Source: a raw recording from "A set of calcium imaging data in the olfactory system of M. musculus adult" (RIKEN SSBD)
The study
In vivo two-photon GCaMP imaging of sensory neuron cell bodies, their axon terminals in glomeruli, and mitral/tufted cells, comparing activity during nasal airflow (natural breathing, artificial sniffing or continuous flow) and during odors at several dilutions.

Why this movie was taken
It is one of a series pairing two odors (guaiacol, acetophenone) with periodic or continuous airflow. This trial is guaiacol 1:1000 with continuous airflow in place of sniff pulses; the odor itself may be pulsed. Odor, dilution and airflow are inferred from file labels; the cells, mitral/tufted dendrites in glomeruli, are also inferred. The GCaMP variant is not recorded. Both panels show the same 509 x 24 µm strip, 0.66 µm per pixel. Top: fluorescence in gray. Bottom: dF/F against the mean of 47-52 s (black no change, red +30%, yellow +80%, white +150% or more, blue -25%, cyan -50%), with 4 µm blur and no detector offset subtraction. There are 207 frames, 0.106 s apart, each the mean of 3 scans, from 47.0 to 68.8 s of a 76 s recording. Stimulus times are not recorded; onset near 54 s is inferred from other trials. There is no motion or bleaching correction, so slow drifts may not be neural. No structure is labelled.

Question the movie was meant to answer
Does fluorescence along the strip change around the inferred odor time under continuous airflow, and if so where, when and in which direction?

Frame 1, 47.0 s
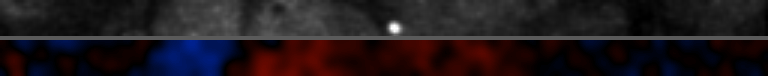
This strip probably crosses several glomeruli of the olfactory bulb, where mitral and tufted cells spread their apical dendritic tufts. In each glomerulus, axons of sensory neurons expressing the same odorant receptor release glutamate onto the tufts, while periglomerular and short-axon cells inhibit both the terminals and the tufts. GCaMP reports the resulting calcium entry, smoothing spikes into slower signals. From other work, airflow alone can drive some sensory neurons mechanically, and sniffing delivers input in rhythmic bursts. Continuous flow removes that imposed rhythm, so this trial asks how guaiacol adds to, or subtracts from, a steadily ventilated network.

About 7 s before the inferred odor onset, the dendrites appear to be fluctuating at rest, and not in unison. Brighter neuropil patches tens of micrometres wide, separated by darker gaps, fit glomeruli and their borders. One patch sits about 10% below its own baseline mean, while its neighbour and the adjoining stretch sit 5-10% above theirs. Opposite signs side by side argue against a uniform brightness shift and suggest glomerulus-specific ongoing activity, though local tissue movement could contribute. The compact, very bright body, roughly 8 µm across, may be a strongly labelled soma; its calcium shows no distinct departure from baseline.

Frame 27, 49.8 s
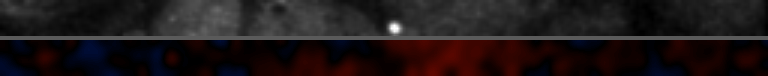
The glomeruli keep fluctuating separately around rest, with no sustained rise or fall before the inferred odor time. The tuft-rich patch that began below its mean returned close to it, sank 6-8% below from 47.7 to 48.0 s, rose about 8% above for a single frame near 48.4 s, and then alternated within the same range. Its neighbour swung from 10% above to 4% below its mean within about 0.4 s. The stretch beyond the bright body dipped about 7% near 48.8-48.9 s, jumped to 12% at 49.6 s, and is still about 7% up.

These swings last a fraction of a second and often stop near glomerular borders, as expected if tufts within a glomerulus share sensory input and local inhibition. Probably spontaneous or airflow-driven receptor input, followed by feedback inhibition, moves each glomerulus independently. The bright body and the dark gaps hold position, arguing against large lateral movement, though small axial shifts could add to the signal. An odor response must therefore outlast or exceed these swings.

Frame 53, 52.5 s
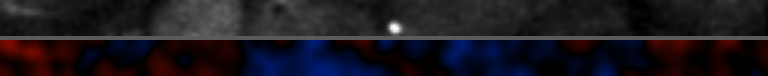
The glomeruli are still fluctuating around rest, and mostly independently. The brightest glomerulus ran through a string of brief rises, to 11% above its mean at 50.3 s, 15% at 50.6 s and 11% at 51.0 s, while its neighbour slipped slightly below baseline. The two seldom rose together, although at 51.6 s both were about 5% low along with the nearer tufts beyond the bright body. Separate receptor inputs explain most of this; a passing loss of shared airflow-driven drive, or short-axon-cell inhibition linking glomeruli, could explain the shared dip, as could slight axial movement.

At 51.1 s the stretch beyond the bright body divided abruptly into a nearer part about 8% up and a farther part about 4% down, so it probably contains at least two glomeruli, each with tufts tied to its own receptor input.

The brightest glomerulus now sits slightly above its mean, while its neighbour has stayed about 5% low since 51.6 s, reaching 10% at 52.0 s. That dip of about 1 s outlasts most earlier swings yet precedes the inferred odor onset, so a modest, brief suppression later would not by itself indicate guaiacol.

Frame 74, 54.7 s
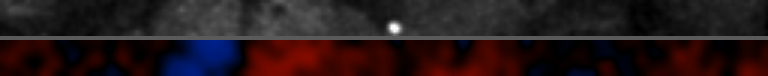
The dendrites have reached the inferred odor time without a response that clearly stands apart from rest. The brightest glomerulus drifted about 9% below its mean by 53.2 s, jumped to about 14% above it at 54.0-54.1 s, and was low again by 54.4 s. A rise this brief probably reflects a short burst of receptor input to tufts that share it, ended by weakening drive or periglomerular inhibition, and it resembles earlier swings.

The neighbouring glomerulus left its long dip by about 53.2 s and now sits about 11% above baseline while the brightest one is about 10% below. The sign flips sharply at the dark gap between them, which favours separate glomerular inputs, perhaps with lateral inhibition, over uniform movement. The far part of the stretch beyond the bright body rose by about 5%, alone, at 53.6 s, which fits its division into at least two glomeruli.

The neighbour's rise, shared modestly by the nearer part of that stretch, could be early guaiacol excitation, but it is no larger than this glomerulus showed at 47.1 s, and only persistence would distinguish it from ongoing activity.

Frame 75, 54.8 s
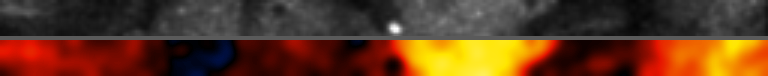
The dendrites now produce the first response that clearly stands apart from rest, and it is selective excitation. Within one 0.1 s frame, tufts across about 70 µm just beyond the bright body rose from under 10% to about 80% above baseline, and tufts at the far end of the strip rose from near baseline to roughly 40-75%. Tufts at the near end have begun to climb, to about 20%. The brightest glomerulus stayed at baseline, and its neighbour only modestly raised.

So fast and patchy a rise probably means that sensory axons whose receptors bind guaiacol released glutamate together, depolarising the tufts they share and admitting calcium through NMDA receptors and voltage-gated channels. The timing fits odor arrival, though no stimulus marker confirms it. The bright body barely moves or changes in dF/F, arguing against movement as the main cause.

The neighbour's earlier rise now looks like ongoing activity, since it did not grow. The rise beyond the bright body stops at an oblique border, and the farther part of that stretch stays within about 10% of baseline, which supports dividing it into at least two glomeruli with different receptors.

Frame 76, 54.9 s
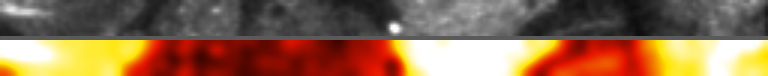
The odor-like excitation is recruiting more glomeruli, with slightly different latencies. Tufts across about 90 µm at the near end of the strip, only about 20% up a frame ago, have jumped to 80% or more above baseline. A thin, elongated process there brightened strongly and may be a dendrite of a responding cell. Tufts beyond the bright body now reach 150% or more, and the far end about 90-150%. The near end trails the tufts beyond the bright body by only about 0.06 s, which could reflect receptors that bind guaiacol less tightly, or axons that reach release threshold later.

The two glomeruli between these regions are only about 10-25% above baseline, so the contrast between glomeruli is growing. The formerly low one has turned slightly positive, which could be weak receptor input or out-of-focus fluorescence from responding dendrites; the same applies to the rise to about 35% in the farther tufts before the far end. No suppression is visible, but small inhibition could be masked by such spillover.

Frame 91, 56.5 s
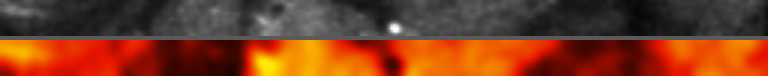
The responding glomeruli are now firing in regular, repeated bursts, while a slower glomerulus joins them. Tufts at both ends of the strip and beyond the bright body peaked together near 55.0, 55.6 and 56.2 s, at about 130-150% or more, and fell to roughly 40-60% between. One burst per 0.6 s suggests common input, probably guaiacol delivered in pulses, since 0.6 s is also the sniff period used in the paired periodic-airflow trials. The resting tufts showed no such rhythm, which argues against airflow pulses or breathing acting without odor, though breathing that gates odor access could still contribute. The three bursts are nearly equal, so neither receptor adaptation nor presynaptic inhibition of sensory terminals is visibly reducing the drive.

The glomerulus bordering the bright body, which I had treated as barely responsive, climbs across bursts from about 15% to 55-65% and falls little between them. Weaker receptor input summed through external tufted cells could produce this slow build-up. Across the dark gap, the brightest glomerulus rose briefly to about 30% in the first two bursts, twice its largest resting swing, and then eased to about 10%. Weak early receptor input probably contributed, with out-of-focus light from its neighbours accounting for part of it; no clear suppression appears.

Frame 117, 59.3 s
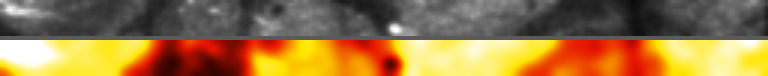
The fast glomeruli keep following the same regular drive, while the slow one has settled onto a plateau. Tufts at both ends and beyond the bright body burst together five more times, near 56.8, 57.4, 58.0, 58.6 and 59.2 s, each time reaching about 125-150% and dropping to roughly 40-55% between. The 0.6 s rhythm holds, as expected of sensory axons volleying with each odor pulse. Peaks at the near end are barely smaller than the first, and those beyond the bright body have eased only by about a tenth, so the receptors and their terminals show little adaptation.

The slow glomerulus holds about 50-70% throughout, with only a small ripple that trails the fast tufts by about 0.1 s. Persistent receptor input, or long-lasting feedforward excitation from tufted cells onto mitral cells, known from slices [PMC12044044], could sustain it. Recurrent synapses among external tufted cells are a weaker candidate, since paired slice recordings did not find them [PMC8664379].

The brightest glomerulus is not wholly silent: it averages about 10-15% above rest, rose to 30% at 57.4 s, and contains small spots reaching roughly 30-40%. It was much weaker at 58.7 s even though the fast tufts were bursting, so spillover from them cannot be the whole explanation. Weak input to a few dendrites could contribute; its marginal dips are no clear suppression.

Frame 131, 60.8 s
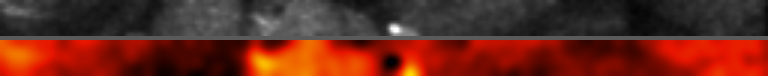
The fast glomeruli lose most of their drive after two more bursts, while the slow glomerulus carries on. Tufts at both ends and beyond the bright body peaked near 59.8 and 60.4 s, still at about 125-145%, and dropped to about 45-50% between. These were the ninth and tenth bursts since 55.0 s, and the 0.6 s interval never changed. The tufts then fell to roughly 20-30%, their deepest trough since the response began. The next rise should have started by now, so the pulse train has probably ended, though one missing rise cannot establish that.

The slow glomerulus eases only to about 40-45%, so it is now the most active. Since its neighbours' calcium signal falls within 0.3 s, spillover or slow indicator decay alone cannot explain its plateau; persistent receptor input or long-lasting excitation from external tufted cells is likelier.

In the brightest glomerulus, spots of about 20-25% return with each burst, suggesting a few weakly driven dendrites. The glomerulus as a whole stays between baseline and 15%, so suppression remains unproven.

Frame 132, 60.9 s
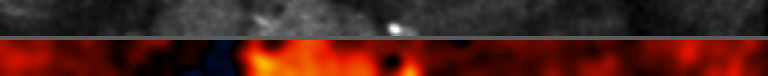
The fast glomeruli are still losing drive, falling below the trough I called their deepest, while the slow glomerulus holds its calcium. In about 0.1 s, tufts at the near end dropped from roughly 25-30% to 10-15% above baseline. Those beyond the bright body fell to about 10%, and the far end to about 20%. So simultaneous a fall probably means that their receptor input ended together, leaving calcium to be pumped out. A burst was due by now on the 0.6 s rhythm and has not begun, so guaiacol's offset is likelier than a longer gap.

The slow glomerulus stays near 40%, its border process near 60%, which strengthens the case for a locally sustained drive and argues against a strip-wide focus shift. A small spot beside the bright body also remains near 50%, and may be a dendrite or cell sharing that drive.

The edge of the brightest glomerulus facing the slow one has slipped up to about 5% below baseline. Lateral inhibition is possible, but a dip this small and brief still matches resting swings.

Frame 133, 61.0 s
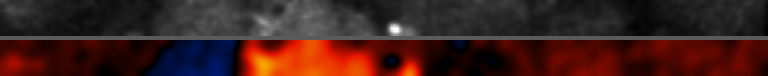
The brightest glomerulus has now dipped below its resting level as a whole, while the fast glomeruli finish unloading calcium. The slight dip I described at its edge has spread in 0.1 s across about 40 µm of tufts, to 5-10% below baseline, and it stops sharply at the dark gap. Beyond that gap, the slow glomerulus still holds about 35-40%. One possibility is that the active slow glomerulus recruits short-axon and periglomerular cells that inhibit its neighbour; another is that weak guaiacol or airflow input to that neighbour has simply lapsed. The depth still matches resting dips, so it must persist to count as suppression.

Tufts just beyond the bright body have returned to within a few percent of baseline, and the near end retains only about 5-10%. The far end lags at about 10%, perhaps through slower calcium clearance or residual input; the farther tufts beyond the bright body also hold about 12%. The continuing decline, with a burst now overdue, makes odor offset more likely.

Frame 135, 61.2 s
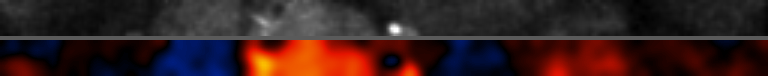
The fast glomeruli have nearly emptied their odor-evoked calcium, and their tufts are returning to unequal, fluctuating rest. The near end is now mostly within a few percent of baseline, apart from one spot near 13%, and the far end has eased to about 4%. Just beyond the bright body, a patch of tufts sits about 4% below baseline for two frames, which is within its resting range. The farther part of that stretch has edged up to about 15%, locally above 20%, and did not empty with the fast tufts. This split again fits separate glomeruli, the farther one keeping some drive after the odor.

The brightest glomerulus mostly recovered within 0.1 s, then dipped about 8% again, so the spreading dip I described was not continuous suppression and still resembles resting swings.

The slow glomerulus stays near 35-40%, and its plateau now outlasts the collapse of its neighbours. No burst has restarted, and the next one is well overdue on the 0.6 s rhythm, consistent with guaiacol ending.

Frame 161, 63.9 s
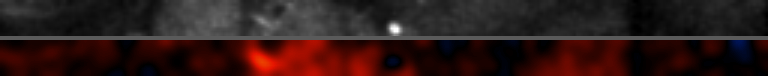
The slow glomerulus is now letting go of its sustained response, seconds after its fast neighbours did. Its tufts held about 33-38% above baseline until 62.2 s, then eased to roughly 25-33% by 63.0-63.3 s and 17-18% now. No burst occurred in the fast glomeruli, so guaiacol has probably ended. The slow fall would then be an after-response winding down, as long-lasting excitation from tufted cells or lingering odor bound by sensitive receptors fades; mitral and tufted cells elsewhere can stay excited for more than 4 s after one odor inhalation [PMC6597857]. Slow calcium clearance in these dendrites is unlikely, because in acetophenone trials of this field the same tufts lose most of a burst within about 0.3 s.

The decline is uneven: an elongated process at the border facing the brightest glomerulus stays near 35%, perhaps a dendrite with stronger drive.

The farther tufts beyond the bright body keep a smaller after-response, about 10-20% throughout, while the nearer ones stay within 10% of baseline. In the repeat guaiacol trial they do the same, so this too is probably lasting drive and not chance activity. The brightest glomerulus swung between 9% below, at 61.8 s, and 13% above, as before odor, so it shows no lasting suppression.

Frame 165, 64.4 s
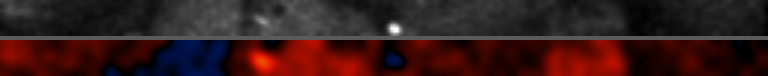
The glomeruli are again fluctuating separately, while the slow glomerulus pauses in its decline. Between 64.0 and 64.1 s the brightest glomerulus fell from about 4% above baseline to 4% below it and has stayed 2-6% low for four frames. Across the dark gap, the slow glomerulus rose slightly to about 22%, then eased to 16-17%, with its border process still near 35%. These opposite shifts could reflect inhibition through short-axon cells, or simply lapsed background input to the brightest glomerulus. The dip is no deeper or longer than those before odor, so suppression remains unproven.

Just beyond the bright body, tufts rose to about 10% for a single frame, which is ordinary flicker. By 64.4 s, farther tufts across about 50 µm had brightened together from 8-10% to 17%, with fairly sharp borders. This fits their being a separate glomerulus, whose after-odor calcium is waxing within the range it has held since the bursts ended; renewed guaiacol is unlikely, since the fast glomeruli did not burst.

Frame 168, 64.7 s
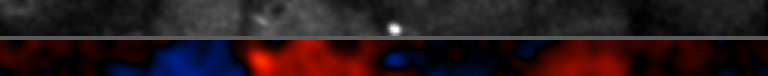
The glomeruli are still fluctuating around rest, and the slow glomerulus and the farther tufts beyond the bright body keep calcium that the others do not hold. The brightest glomerulus climbed back to baseline by 64.5-64.6 s, then fell about 7% below it again within a frame. Its earlier dip was therefore interrupted, which weakens the case for continuous inhibition.

Over the same two frames, near-end tufts eased from about 9% to 2%, and tufts just beyond the bright body returned from about 4% to baseline. A brief loss of shared airflow-driven input, or inhibition spread by short-axon cells, could lower several glomeruli together; slight axial movement is also possible, and each change is within resting size.

The slow glomerulus stays near 16-21%, its border process near 32%, so its decline has stalled, probably on residual receptor input or long-lasting excitation from tufted cells. The farther tufts hold about 13-14%, so their signal is more than single-frame flicker.

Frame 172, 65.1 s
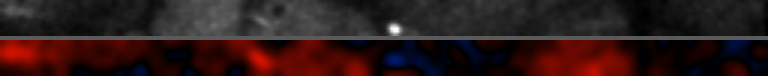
The brightest glomerulus has come out of its dip and briefly overshot, while the farther tufts beyond the bright body moved the opposite way. Its tufts climbed from 7% below baseline at 64.7 s to about 7% above at 64.9 s and 10% above at 65.0 s, then eased. Returning background input from sensory axons or release from periglomerular inhibition could drive this; either way, the dip again ended too soon to count as suppression after guaiacol. The farther tufts sagged from about 13% to 6% by 64.9 s, then recovered, so a uniform focus shift is unlikely and their lingering signal waxes and wanes.

At the near end, the elongated process jumped within the last frame to about 20-25%, and the surrounding tufts to 9%. That may be a small spontaneous or airflow-driven burst, far weaker than the odor bursts and not yet shown to persist. The slow glomerulus held about 17% at 65.0 s and has now slipped to 10%, its border process easing with it from about 34% to 23%.

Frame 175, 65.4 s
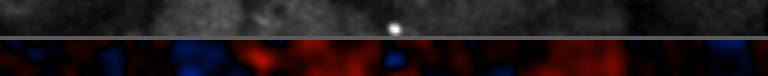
The near-end tufts let their small burst die away, so it was a brief resting event and not renewed guaiacol drive. The elongated process there fell from roughly 20-25% above baseline to baseline within 0.3 s, and the surrounding tufts from 9% to baseline, as expected if a short spontaneous or airflow-driven volley from sensory axons stopped and the dendrites cleared the calcium.

The brightest glomerulus slipped from about 4% above baseline to 3% below within 0.1 s and stayed there, while the slow glomerulus held about 8-12% across the dark gap. Lapsed input or lateral inhibition could explain this, but the dip is smaller than those before odor. The farther tufts beyond the bright body keep about 8-13%.

The bright body shows a deficit of perhaps 10% along one edge, with a slight gain along the opposite edge. That pairing fits a displacement of about 0.25 µm since the baseline period, while the surrounding tissue has moved less than 0.1 µm. So small a shift is unlikely to create the nearby border process's lingering signal, now near 18%, which more probably reflects continued drive.

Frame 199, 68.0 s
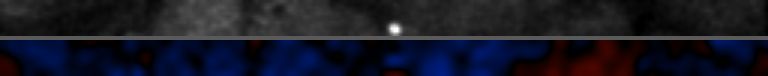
The slow glomerulus finally gives up its after-odor calcium, five to six seconds after its fast neighbours did. Its tufts slid from about 8-11% above baseline to near it by 66.3 s, rose to 7% at 66.6 s, dipped to 9% below at 67.0 s, recovered briefly to 6% above at 67.4 s, and are now about 4% below. Its border process held near 17% until 66.7 s, then lost its signal by 66.9 s. The bright body's small displacement stayed constant throughout, so it does not explain that process's lingering signal; fading receptor input or long-lasting tufted-cell excitation is likelier.

The brightest glomerulus alternates between 13% below, at 66.6 s, and 8% above, as at rest, so its dips are still not guaiacol suppression. By 68.0 s most glomeruli sit 2-7% low together, perhaps through reduced background drive or lasting inhibition, though axial drift or bleaching could do the same. Only the farther tufts beyond the bright body stay up, at about 5%, after dropping to 2% at 66.3 s and rebounding to 12%; their after-odor signal is fading unevenly.

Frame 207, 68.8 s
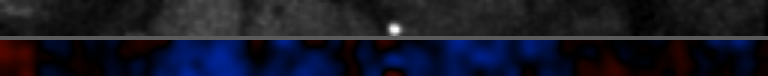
The brightest glomerulus still produces its own brief events at rest: its tufts rose from about 5% below baseline at 68.0 s to 8-9% above by 68.3-68.4 s, then fell to 10% below by 68.7 s. A short spontaneous or airflow-driven volley, ended by lapsing input or periglomerular inhibition, would fit. Because the slow glomerulus stayed about 5-8% low across the dark gap, a uniform focus shift is unlikely.

The shared lowering I described at 68.0 s was therefore only partly sustained. It persists at 5-9% in the slow glomerulus and the tufts just beyond the bright body, perhaps as reduced background drive or after-odor inhibition. Uniform bleaching fits poorly, since both ends of the strip are at baseline, but local drift remains possible. The farther tufts have faded to baseline.

Overall, the tufts responded near the inferred odor time with selective excitation: ten bursts at 0.6 s intervals in the fast glomeruli, and a slow, outlasting rise in one. Suppression by guaiacol remains unproven.

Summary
Sensory axons sharing one receptor converge on a glomerulus and excite its mitral and tufted dendrites, while local interneurons inhibit both. The inferred tufts, reported by GCaMP calcium, fluctuated by up to about 15% around rest from 47.0 to 54.7 s, mostly independently between glomeruli. At 54.8-54.9 s, close to the inferred odor time, tufts at both ends of the strip and beyond the bright body rose abruptly, reaching 150% or more in places. These fast glomeruli burst together ten times, from 55.0 to 60.4 s, at a steady 0.6 s interval and with little loss of strength, probably because receptor input came in volleys. The glomerulus bordering the bright body instead climbed over about 1.5 s to a 50-70% plateau with only a small ripple. Its brightest neighbour reached about 30% in the first two bursts, then averaged 10-15%. After the tenth burst the fast glomeruli emptied their calcium within about a second. The slow one held 33-40% until 62.2 s and reached baseline near 66.3 s; the farther tufts beyond the bright body kept 10-20% until about 65 s. Resting fluctuations then continued, with the slow glomerulus and the tufts just beyond the bright body 5-9% low at the end.

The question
Mostly answered. Fluorescence clearly changed near the inferred odor time, and upward. The 54.8 and 54.9 s frames show a strong rise at both ends and beyond the bright body; 56.5-60.2 s lies within the regular bursts and the slow glomerulus's plateau; 60.9 s shows it outlasting the others. The repeat guaiacol trial gives the same map and time course. Acetophenone in the same field instead drives the brightest glomerulus strongly and leaves the near end almost silent, so the pattern depends on odor. No glomerulus showed suppression beyond its resting swings: the brightest one's dips, including those at 64.7 and 68.8 s, match pre-odor ones. The same field does reveal suppression after acetophenone, when the slow glomerulus sits about 20-25% low for seconds. Percentages understate the true change, most in dim glomeruli, because the detector offset was not subtracted. There are still no stimulus or breathing records and no odor-free trial.

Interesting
1. The slow glomerulus built up gradually and outlasted its neighbours by five to six seconds, as it did in the repeat trial. With acetophenone, the same tufts burst fast and lost most of a burst within 0.3 s, so slow calcium clearance is unlikely. Persistent receptor input, or long-lasting feedforward excitation from tufted onto mitral cells [PMC12044044], could sustain it; recurrent synapses among external tufted cells were not found in slices [PMC8664379]. I am confident of the time course, not the cause. Imaging sensory terminals and tufts together, with glutamate blockers, would separate these.

2. The fast glomeruli burst every 0.6 s despite continuous airflow, although no such rhythm was present before odor. The periodic-airflow trial shows the rhythm before odor as well, and during odor has the same ten-burst train. So the odor itself was probably pulsed at the sniff rate, and the tufts follow odor pulses without airflow pulses. Breathing that gates odor access remains possible. Recording valve commands, nasal pressure and respiration, and testing steady odor, would distinguish these.

3. The brightest glomerulus swung by up to about 15% either way with the same amplitude before and after the response, and largely independently of its slow neighbour. Background receptor input and local inhibition could produce this. I am moderately sure it is neural, since it does not follow the small measured movement, but axial movement remains possible. A calcium-insensitive second fluorophore, naris closure and interneuron silencing would test this.

